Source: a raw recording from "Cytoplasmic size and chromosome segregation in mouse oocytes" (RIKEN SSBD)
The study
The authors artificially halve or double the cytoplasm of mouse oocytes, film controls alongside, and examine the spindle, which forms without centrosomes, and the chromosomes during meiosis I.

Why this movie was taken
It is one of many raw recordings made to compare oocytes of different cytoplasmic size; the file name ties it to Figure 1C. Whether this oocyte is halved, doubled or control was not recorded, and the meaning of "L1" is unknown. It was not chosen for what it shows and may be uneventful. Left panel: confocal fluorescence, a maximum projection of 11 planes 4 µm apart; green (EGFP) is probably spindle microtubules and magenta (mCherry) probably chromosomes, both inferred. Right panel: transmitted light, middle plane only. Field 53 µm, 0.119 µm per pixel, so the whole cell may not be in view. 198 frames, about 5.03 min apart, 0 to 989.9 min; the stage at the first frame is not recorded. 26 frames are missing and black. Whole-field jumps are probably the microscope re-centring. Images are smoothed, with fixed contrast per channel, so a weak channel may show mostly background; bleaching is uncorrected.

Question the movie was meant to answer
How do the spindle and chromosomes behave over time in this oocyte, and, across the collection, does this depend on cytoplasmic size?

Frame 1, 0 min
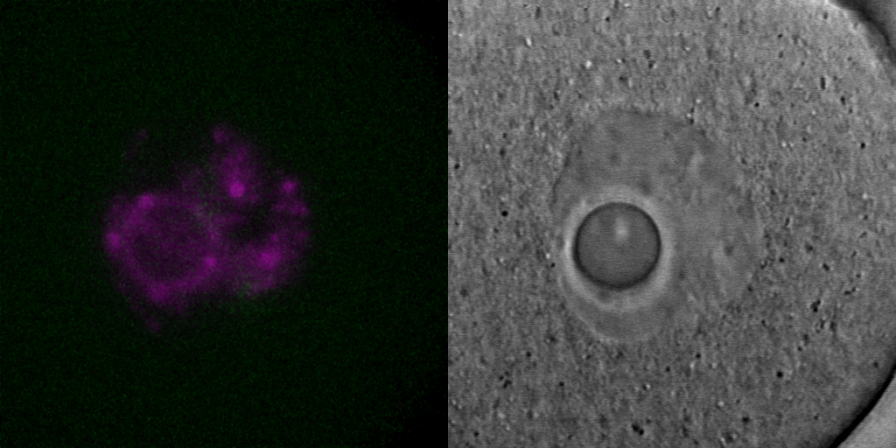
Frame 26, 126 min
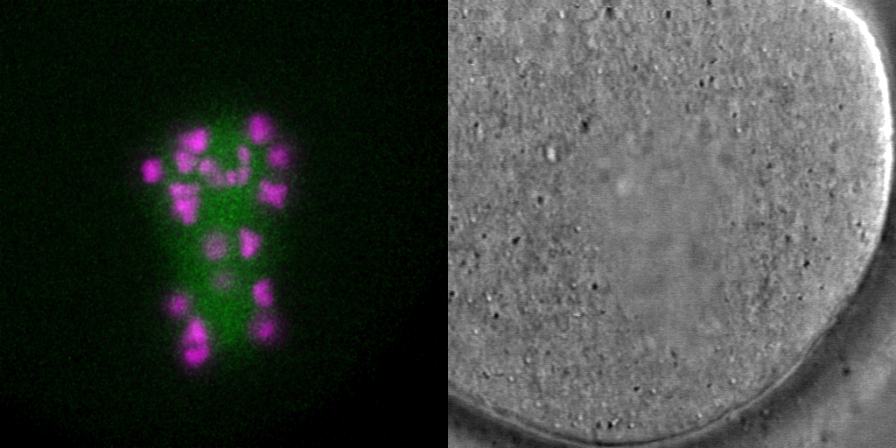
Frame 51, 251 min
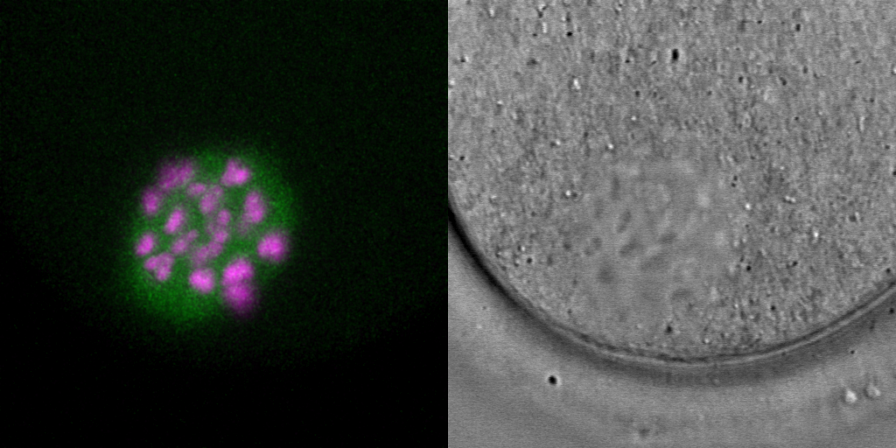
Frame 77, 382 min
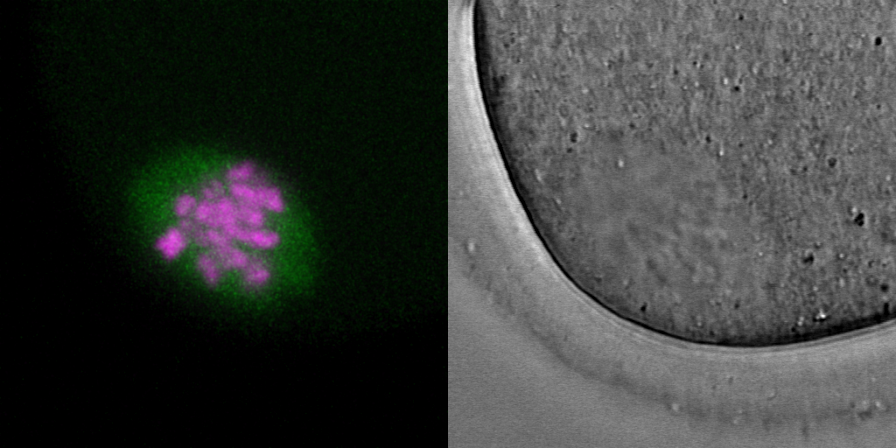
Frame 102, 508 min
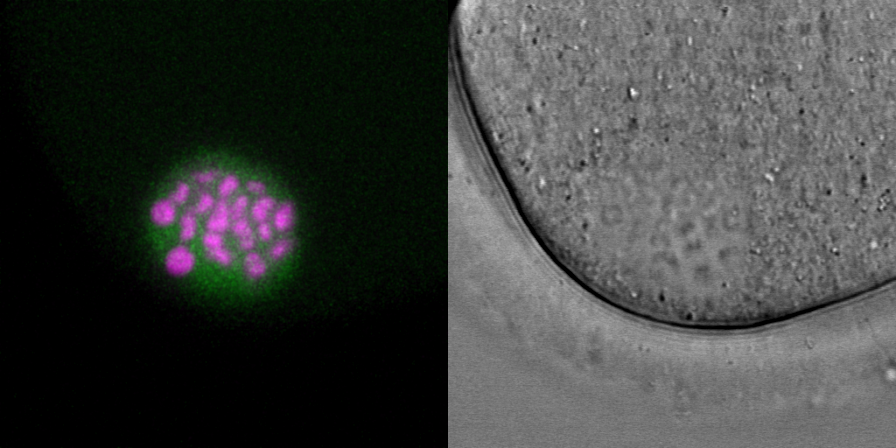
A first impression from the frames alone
Spindle is already a long column within about 45 min of breakdown, with chromosomes in two unequal end groups before any plate exists. Frames: the chromatin clump at 55 min is already elongated. By 80 min a microtubule-marker column nearly 30 µm long carries chromosomes at both ends and few between. At 111 min one end holds clearly more bodies than the other, and the gap fills by 166 min. Established: mouse oocyte spindles usually begin as a round apolar mass and elongate over hours. Inference: outward sliding may have preceded stable kinetochore attachment, and the elongated chromatin clump may have set the first axis by localised chromosome-driven assembly. It could matter for segregation if early end groups favour wrong attachments. Size class is unknown, so volume cannot be invoked.

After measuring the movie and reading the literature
One egg's spindle stretched early, chromosomes at ends
In one of four mouse egg cells filmed, the chromosome-separating spindle was already about 28 to 33 µm long 40 to 85 minutes after the nucleus opened, with most chromosomes bunched unequally at its two ends, while the other three still had roughly round spindles about 15 µm across.

Several parts of the first reader's account cannot be tested here. Whether sliding preceded stable attachment needs kinetochore markers; dependence on cell size needs labels; three-dimensional shape needs z-stacks. One part was tested and did not hold up as a rule: the chromatin clump's axis fits the spindle to about 15 degrees in this oocyte, but lies nearly perpendicular to it in another.

What is seen is clear, in 1 of 4 oocytes. Normally a mouse oocyte builds a round microtubule mass after its nuclear envelope breaks down, gathers chromosomes in a belt and only later stretches (PMC12457643). Here, 40 minutes after breakdown, the spindle is 28 µm long, and at 70 minutes 33 by 12 µm. Changing the threshold does not remove this (aspect ratio 2.4-3.1), nor does an axial profile without ellipse fitting. Projection can shorten but not lengthen an object, though flattening in depth is not excluded. Missing frames hide the moment of splitting. Chromosome signal in the thirds was 0.51, 0.10 and 0.39 at 80 min of movie time and 0.61, 0.09 and 0.30 at 111 min.

The other 3 of 3 are roughly round at 45-85 min (aspect ratio about 1.1-1.3), and the same measure detects their elongation at 97, 112 and 141 min. That all three are columns seen end-on is very unlikely. The end grouping differs less than the length: middle-third share 0.14-0.22 here, 0.25-0.45 in the others, because chromosomes on a ball's surface also leave the middle thin.

The spindle then widens from 12 to 16 µm while still about 28 µm long, and the middle refills. The later shortening to 22 µm is partly tilt, so full retraction is weakly supported.

The best inference is precocious bipolarization, a known kind of event. Controls are reported to make several attempts before settling at 3.4 ± 1.3 h (PMC7253481). The nearest paper opened, PMC5797964, shows that forcing early bipolarity with HSET scatters chromosomes from pole to pole by 1.5 h. What remains new is one example, without a recorded motor perturbation, of unequal end groups that later refill. Its cause is unknown: outlines hint at a larger cell (67-72 against 57-65 µm), but a later frame reads 62 µm and fits are poor; early green foci look weaker, but contrast confounds this.

No consequence is shown. Anaphase came at about 8.5 h, not delayed. The source paper was unreadable beyond its abstract.

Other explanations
1. Projection or edge-on flattened ball in main: about 5%. For: no z-stacks, and the widening from 12 to 16 µm could partly be a flattened column turning about its long axis. Against: projection cannot lengthen; 33 µm is twice the others' ball; no later ~33 µm wide face.
2. The others are columns seen end-on, so main is ordinary: very unlikely. A 32 x 12 µm column must lie within about 16-21 degrees of the optical axis to look 15-16 µm long, 4-7% per oocyte if orientations are random, and this would have to hold in 3 of 3.
3. Later shortening is only tilt: about 15%. For: late frames look increasingly end-on and other2 also shortens and rounds in projection (26.5 to 21.8 µm). Against: width had already grown by +150-175, when length was still 27.9 µm; tilting an axially symmetric column does not widen it. So early widening is well supported, late retraction much less.
4. Chromatin clump sets the axis: about 20% for this cell. For: clump 104-106 degrees, spindle 87-90. Against: other3's clump (AR 2.05-2.21, 51-60 degrees) is 80-90 degrees from its spindle (140); a 15 degree match is about 1 in 6 by chance.
5. Larger cytoplasm: about 20%. For: outlines 67-72 µm against 57-65. Against: poor partial-arc fits, main reads 62 µm at frame 70, plane need not be the equator, class unrecorded.
6. Fewer or unequal early MTOC foci: about 15%. For: weaker pre-breakdown green foci in main (0.08-0.23 of later spindle, others mostly 0.22-0.58). Against: other3 has one value of 0.11; contrast and marker confound it.
7. Marker dose or injection effect: about 15%; untestable with per-movie contrast. Anaphase timing is not delayed.
4-7 are candidate causes, not exclusive.

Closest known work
PMC5797964 (passages opened; nearest). HSET/kinesin-14 overexpression in mouse oocytes: spindle bipolar at NEBD+1h30, extended, chromosomes scattered from pole to pole, later misalignment. Same: early extended spindle with chromosomes out to its ends. Different: forced by overexpression; the passages read do not describe two unequal end groups or widening and refilling.
PMC7253481 (passages opened). Controls make multiple attempts before stable bipolarity at 3.4 ± 1.3 h; extra Prc1 gives rapid bipolarization and errors. Same: transient attempts. Different: end-grouped chromosomes not described in the passages read.
PMC12457643 (passages opened). KIF11 sliding elongates a spherical spindle after belt formation: the baseline this cell departs from.
PMC12214816 (passages opened). Bipolarization starts before stable attachment; NDC80-9D spindles over-elongate with normal timing.
PMC4501430 (passages opened). PLK1 inhibition gives transient monopoles with clumped chromosomes; a different phenotype.
Left as new: one example, without a known motor perturbation, of unequal end groups that refill the middle.

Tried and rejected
- Clump axis as a general rule: fails in other3; other2 and other4 clumps nearly round for most of the window.
- Inheritance of end groups from chromatin lobes: neck unstable (fraction above 0.21, 0.37, 0.35, 0.03 in frames 10-13) and frames 14-15 missing.
- Delayed anaphase: none. Main about frame 109-110 (~8.5 h), other2 ~8.6-8.8 h, other4 ~7.0-7.1 h, other3 none by the end.
- Poorer later alignment: middle share 0.52 against 0.82-0.94 at +180-240, but main is tilted, so not claimed.
- Threshold choice as the cause of the elongation: rejected.
- Others being end-on columns: rejected as very unlikely.
- other4 chromosome-length spikes in a check probably come from a neighbouring oocyte. The first axial-profile run failed and was rerun.

